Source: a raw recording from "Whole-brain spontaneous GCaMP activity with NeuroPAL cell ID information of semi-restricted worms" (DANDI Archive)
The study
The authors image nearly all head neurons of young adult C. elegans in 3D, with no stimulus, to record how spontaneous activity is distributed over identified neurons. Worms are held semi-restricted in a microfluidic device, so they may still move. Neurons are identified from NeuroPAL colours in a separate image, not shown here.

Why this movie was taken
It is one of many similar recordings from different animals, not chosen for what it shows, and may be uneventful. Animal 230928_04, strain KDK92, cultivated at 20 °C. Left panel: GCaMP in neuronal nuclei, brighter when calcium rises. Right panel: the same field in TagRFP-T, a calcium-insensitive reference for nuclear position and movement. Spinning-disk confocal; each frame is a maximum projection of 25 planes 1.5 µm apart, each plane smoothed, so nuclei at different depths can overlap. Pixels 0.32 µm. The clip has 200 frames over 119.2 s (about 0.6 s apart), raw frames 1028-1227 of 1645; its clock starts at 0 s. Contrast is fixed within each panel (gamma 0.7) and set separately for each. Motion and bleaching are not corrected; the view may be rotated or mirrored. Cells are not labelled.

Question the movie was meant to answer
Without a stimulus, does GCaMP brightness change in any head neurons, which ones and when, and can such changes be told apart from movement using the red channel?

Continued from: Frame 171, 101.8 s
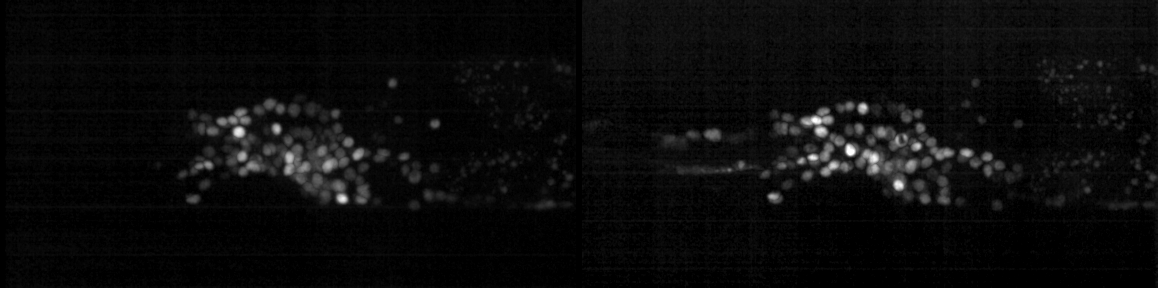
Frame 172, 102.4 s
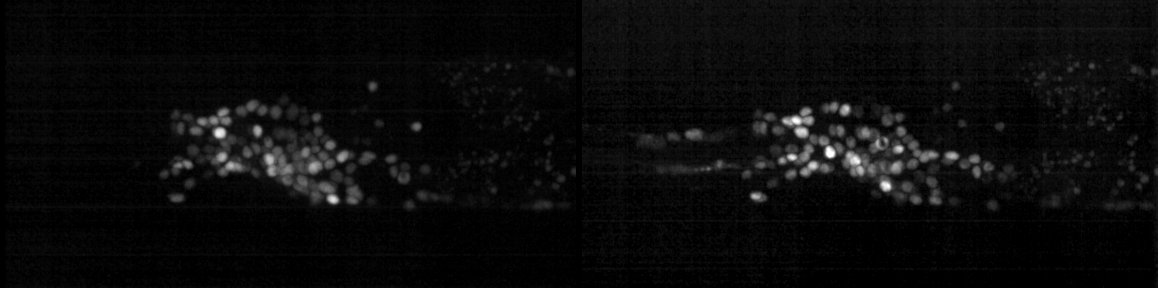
The worm speeds up the noseward movement that began after 100.6 s. Its upper and middle ganglia and the isolated rear neurons travel nearly two nuclear diameters in about 0.6 s, at least as far as in the previous 1.2 s. The lower-front nuclei advance almost as far, while the lower-rear-edge neurons move only about half to one diameter. The drag is therefore greatest at the lower rear rather than along the whole lower edge. Body muscle pushing forward, combined with a head bend or channel contact at that corner, could do this; the frames do not separate them.

Calcium keeps its direction of change: the upper-front and lower-rear-edge neurons stay strong in GCaMP and the rear-middle neurons are still fading, despite the displacement. A smaller front neuron brightens as the push begins, without a TagRFP-T rise. The main exchange was well under way before the rapid push, so it fits a command state that precedes forward movement, but does not show that these cells cause it. Any calcium response to the push itself could still be hidden by GCaMP's lag.

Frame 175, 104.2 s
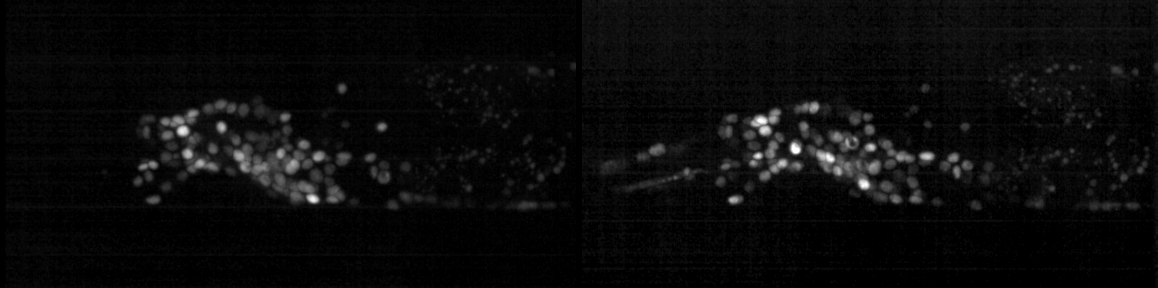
The worm carries its noseward push on and bends its nose toward the lower side, while new calcium rises begin in the rear half of the cluster. The upper and front ganglia and isolated rear neurons advance three to three and a half nuclear diameters, at a fairly even pace until 103.6 s and then at about half that speed. The lower-front and lower-rear-edge neurons cover only about two, so the drag again involves the whole lower edge. The nose-directed processes swing from nearly level to clearly tilted, mostly by 103.6 s. As around 10 s, this combination suggests head-muscle contraction on the lower side added to forward displacement, which channel drag alone explains less well.

The upper-front and lower-rear-edge neurons remain strong in GCaMP, and the rear-middle neurons active during the earlier backing remain dim. Between these, a rear-middle neuron with little TagRFP-T nearly doubles its GCaMP, and the upper-rear neuron starts to brighten modestly, while TagRFP-T in neither keeps pace. Calcium is therefore probably starting to rise in both as the push slows. The small front neuron that brightened at the start of the push peaks near 103 s and fades, so its signal is brief while that of its neighbours lasts.

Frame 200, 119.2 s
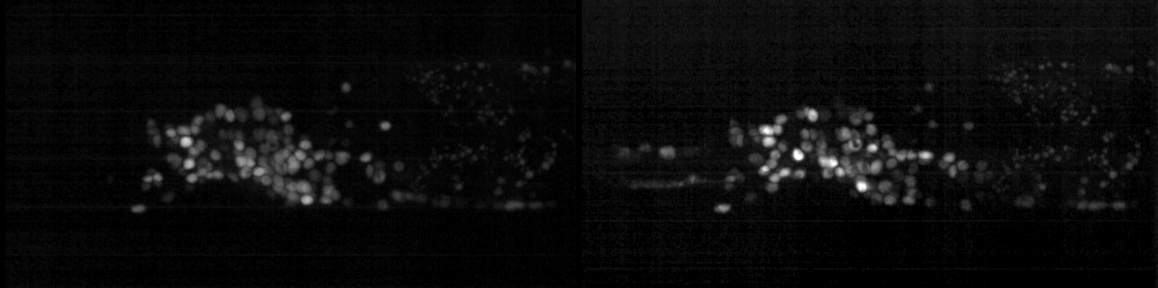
A set of rear neurons fires together in one calcium transient that does not match reversal timing. Two adjacent rear-middle neurons and the upper-rear neuron rise from about 104-105 s, peak near 109-110 s and fall from about 111-114 s, largely fading by 119.2 s. TagRFP-T changes little, so calcium has probably changed. The middle neuron and the rearmost rear-middle neuron of the earlier backing group stay dim. One active nucleus lies on or beside the third member, so it may be another cell. The lower-rear-edge neuron fades between about 105 and 111 s, then brightens again after 115 s. The upper-front neuron dims only slightly.

The upper ganglia advance about another nuclear diameter by 109 s, then creep while the lower-front nuclei continue noseward. The head retreats two to three diameters between 114.4 and 116.8 s, and the upper ganglia partly recover afterward. The nose-directed processes level out, probably as head muscle releases the bend.

The transient rises during a slowing advance and begins to fall before the retreat. Because most of the backing group does not join, it says little against my reversal-interneuron guess; it looks like a separate ensemble, near the upper-rear neuron's usual time after a turn noseward. Several neurons clearly change spontaneously and separably from movement, but their identities and command roles remain unresolved.

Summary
The worm's head ganglia use mostly graded signalling. Depolarisation admits calcium, and nuclear GCaMP reports it with some lag. With no stimulus, activity passed repeatedly between small neuron groups. A middle and two rear-middle neurons were strong at 0 s, fell until about 16 s, rose again from about 17-20 s, stayed high until about 45 s and declined gradually to 57-60 s. They rose once more from 60-62 s and fell from about 89 s until after 101 s. A front group did the opposite, high around 9-18, 50-62 and from about 98 s. The upper-rear neuron was active near 13-19, 49-62 and 105-115 s, the last time with two rear-middle nuclei. A lower-edge neuron and a partner below the middle neuron formed a third pattern, high in the first 12 s and again from about 88-95 s.

The head meanwhile advanced, retreated and sheared, probably through muscle contraction against the channel. Displacement and calcium were only loosely coupled: the rear-middle neurons stayed high through noseward movements at 39 s and 74-77 s. A persistent motor-command state is plausible; the late transient involved mostly other cells and neither supports nor excludes a reversal role.

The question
The movie answers largely yes for whether and when. GCaMP changes in at least ten head neurons without a stimulus, and the larger changes can be separated from movement: after following each nucleus, GCaMP varies about two- to thirteen-fold, while TagRFP-T in the same nuclei mostly varies by a quarter to a half. The rear-middle neurons are strong at 31.1 s and dim at 57.5 s, when upper-rear and front neurons are strong instead. A lower-rear-edge neuron is strong at 95.8 s, dim near 113 s and brightening again at the end. Changes during near-stillness, at 96-100 s, are most convincing. Smaller changes in crowded or deforming regions remain ambiguous, because projected nuclei overlap, and the brightest nuclei exceed the display range. "Which ones" is answered by position: the same nuclei can be followed between episodes, but no cell is identified.

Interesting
1. The middle and rear-middle neurons alternate with front and upper-rear neurons three times (around 20, 50 and 60-67 s), and partly from 90 s. Over the whole clip the rear-middle neurons and the upper-front neuron are strongly anticorrelated (r about -0.8). This could be opposing reversal and forward command states, like the long-lasting anticorrelated AVA and RME activity in restrained worms (PMC13661047). At about 20 and 60 s the exchange starts before the head pulls back, yet correlation with head velocity over the clip is weak. I am sure of the alternation, unsure of the roles. NeuroPAL identities and body-wave tracking would test it, followed by silencing candidate cells.

2. The lower-edge neuron and its partner rise and fall together (r about 0.9), largely independently of the alternation, and twice they are high while middle neurons decline. They may be turn-related neurons active as reversal activity ends. Confidence in that role is low, with two full episodes, one of them during noseward movement. Identification and event-triggered averages against head bending would test it.

3. The upper ganglia repeatedly slide past the lower edge, stretching nuclei (39-45 and 74-88 s). The deformation is clear, its cause is not: one-sided muscle contraction or channel drag. If the tissue strains this much, mechanosensitive neurons might respond. Muscle calcium imaging, visible channel walls, and passively displaced paralysed worms would separate these, with mechanosensory mutants testing any neural response.

